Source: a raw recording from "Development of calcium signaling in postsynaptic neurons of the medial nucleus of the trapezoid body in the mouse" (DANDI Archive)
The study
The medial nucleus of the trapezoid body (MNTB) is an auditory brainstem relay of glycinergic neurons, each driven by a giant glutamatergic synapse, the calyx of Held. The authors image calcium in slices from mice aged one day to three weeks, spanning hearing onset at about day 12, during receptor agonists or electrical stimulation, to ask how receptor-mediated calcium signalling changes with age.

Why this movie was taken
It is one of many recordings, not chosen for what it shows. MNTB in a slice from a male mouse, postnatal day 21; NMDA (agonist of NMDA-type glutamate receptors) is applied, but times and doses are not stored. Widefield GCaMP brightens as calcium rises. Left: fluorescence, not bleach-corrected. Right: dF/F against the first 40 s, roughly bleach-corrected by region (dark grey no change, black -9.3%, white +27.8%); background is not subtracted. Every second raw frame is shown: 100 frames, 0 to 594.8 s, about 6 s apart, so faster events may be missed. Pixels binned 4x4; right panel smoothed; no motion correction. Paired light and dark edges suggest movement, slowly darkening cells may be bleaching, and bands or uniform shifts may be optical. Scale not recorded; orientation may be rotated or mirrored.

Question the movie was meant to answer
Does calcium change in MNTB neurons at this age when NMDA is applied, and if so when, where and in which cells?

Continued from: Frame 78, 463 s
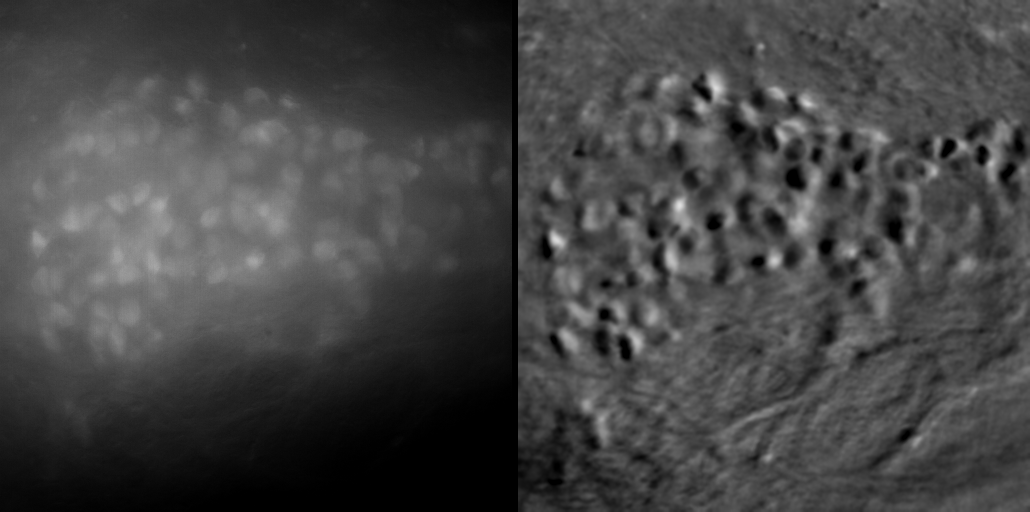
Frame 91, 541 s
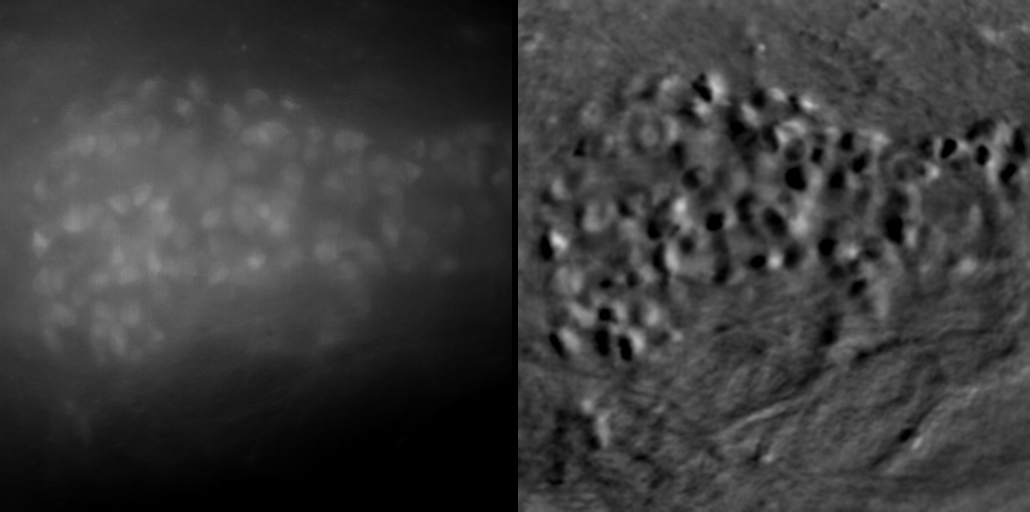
The MNTB neurons give no fresh response between 463 and 541 s: the lower light level persists, no soma is newly recruited, and the lighter ones at the nucleus's end and the wedge outside the border keep their contrast with nearby tissue. Because the 463 s drop did not reverse within these 78 s, it was a lasting change in light rather than a passing flicker.

The slow change is loss. Somata, fibre-rich tissue and the tapering end all fade at about 20% per 100 s, and dark discs, especially in the cluster at the nucleus's end, deepen slightly. A fade so evenly shared is more like bleaching than calcium leaving the neurons, although a late part of recovery could be hidden in it. Discs already below baseline are unlikely to be reporting calcium clearance. The climb that began near 144 s and continued past 210 s remains the firm evidence for a response, and the time of its end cannot be fixed.

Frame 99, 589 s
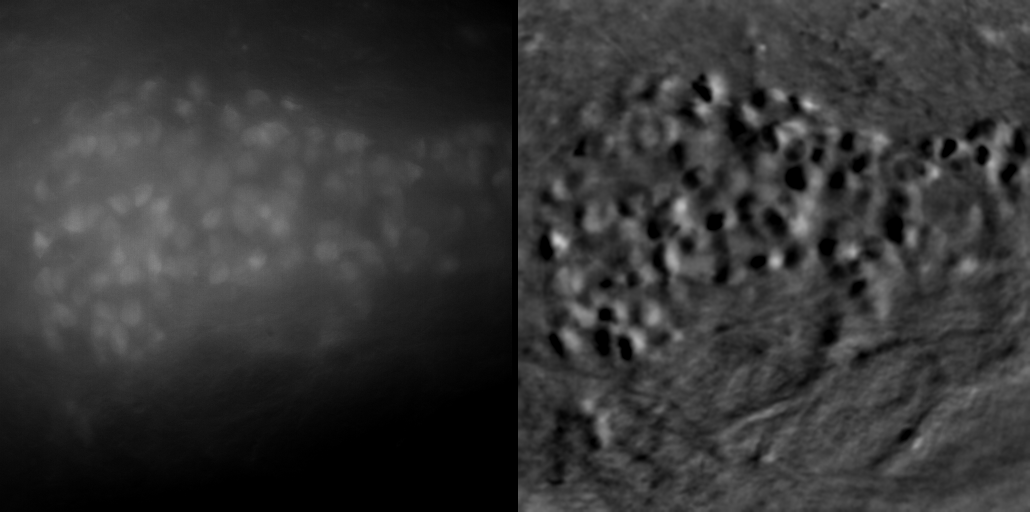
The MNTB neurons end much as they were at 541 s: no soma is newly recruited, and none clears calcium relative to its neighbours through 589 s. The lighter somata, the wedge outside the border and the dark discs keep their outlines and contrast. The nucleus and the fibre-rich tissue keep fading together at about 20% per 100 s, a shared loss more like bleaching than calcium leaving neurons.

The present mosaic of pale and dark discs says little about calcium, because drift and refocusing can produce it. The earlier climb is a different matter. It brightened the nucleus as a whole in raw fluorescence, began at one end and reached the other, and so is hard to get from displacement or focus. It therefore still stands as a modest response, consistent with NMDA receptors persisting in at least some of these neurons at this age; magnesium block, low receptor number or poor cell health could explain why it was not larger.

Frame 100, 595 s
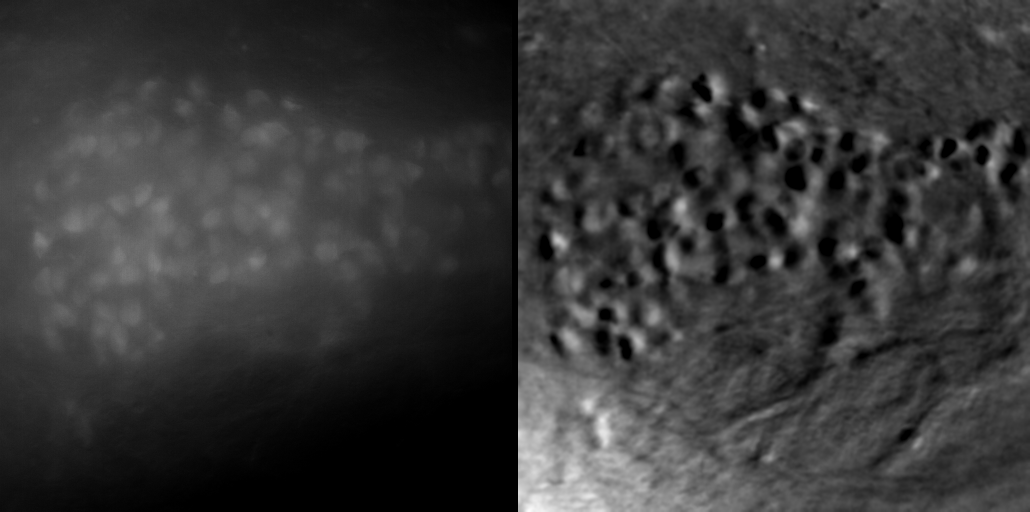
The MNTB neurons end the recording without a calcium change of their own: between 589 and 595 s the lighter somata, the wedge outside the border and the dark discs keep their pattern, and most of the nucleus dims by 2 to 3%.

What changes is the dim, sparsely labelled tissue beyond the nucleus's end, which brightens abruptly in a smooth gradient that fades towards the somata. Two labelled structures there, perhaps outlying cells or processes, rise with their surroundings and keep their shape, and only the nearest somata lift slightly. A glial calcium wave or spreading depolarization could in principle cross tissue this fast, but either should follow cells or have a front. Stray light over very dim tissue, where a small offset gives a large dF/F, is more likely, and as this is the last frame, persistence cannot be tested.

The flash therefore adds no evidence for NMDA action. The nucleus-wide climb from about 144 s remains the response, and its recovery cannot be separated from bleaching.

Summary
MNTB principal neurons normally fire when calyceal glutamate opens fast AMPA receptors. NMDA receptors can add calcium entry, limited by magnesium block; other work finds them still present after hearing onset, mainly as GluN2A/GluN2C (PMC5541344). From 0 to 138 s the neurons stayed at rest, fading about 9% per 100 s while the slice drifted. From 144 s calcium rose across the nucleus, starting at its broad end and adjoining border and reaching half its size at the tapering end 12 to 18 s later. By 180 s every tracked soma was above its bleaching trend, and by 210 to 258 s the typical gain was 18 to 20%. The elevation then ebbed, slowly at first and faster after about 400 s, but fibre tissue faded at the same rate, so clearance cannot be separated from bleaching. From about 222 s drift and changing focus produced a mosaic of pale and dark discs. A uniform loss of about 10% at 463 s was optical, as were the banded flashes and, probably, the last one.

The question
Yes: calcium very probably rises in the MNTB at this age, from about 144 s, peaking broadly between about 210 and 260 s. It involves the whole nucleus, with a gradient from one end to the other, and about a third of the somata exceed their surroundings by more than 2% at 180 s. In the rest, light scattered from neighbours and neuropil could supply part of the gain. The frames at 150, 162, 180 and 210 s show the spread. Raw fluorescence of the nucleus climbed about 8% against bleaching, unevenly and in sequence, which drift, focus or lamp output explain poorly. Two other NMDA recordings from the same dataset, at days 21 and 14, rise on a similarly slow course, while another at day 21 does not, so the effect is plausible but not uniform. Because dose and timing are not stored and there is no antagonist, NMDA remains the likely rather than the proven cause, and the time of recovery is unknown.

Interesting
1. Compact, angular, very bright cells rose and later faded with the tissue around them rather than beyond it. They may be calcium-loaded or injured neurons with little response of their own; in neonatal cortical slices, GCaMP-filled neurons did not take part in evoked activity (PMC11232372). Confidence is low; a viability dye, a calcium-insensitive reference fluorophore and focus stacks would help.

2. Some somata have a dim centre and others are filled. Nuclear exclusion of the sensor fits the rims, and nuclear entry, linked to calcium overload and injury (PMC11232372), could fill the others, but focal depth could too. Confidence is moderate for the pattern, low for the cause. A nuclear stain with confocal imaging, then each cell's response to high potassium, would test it.

3. The rise swept from one end of the nucleus to the other. NMDA may have washed in from that side, or receptor content or magnesium block may vary along the nucleus, perhaps with its tonotopic axis. Confidence is good for the sequence, low for the cause. Reversing the direction of perfusion would separate the two, with vehicle, an NMDA antagonist and magnesium-free solution as controls.

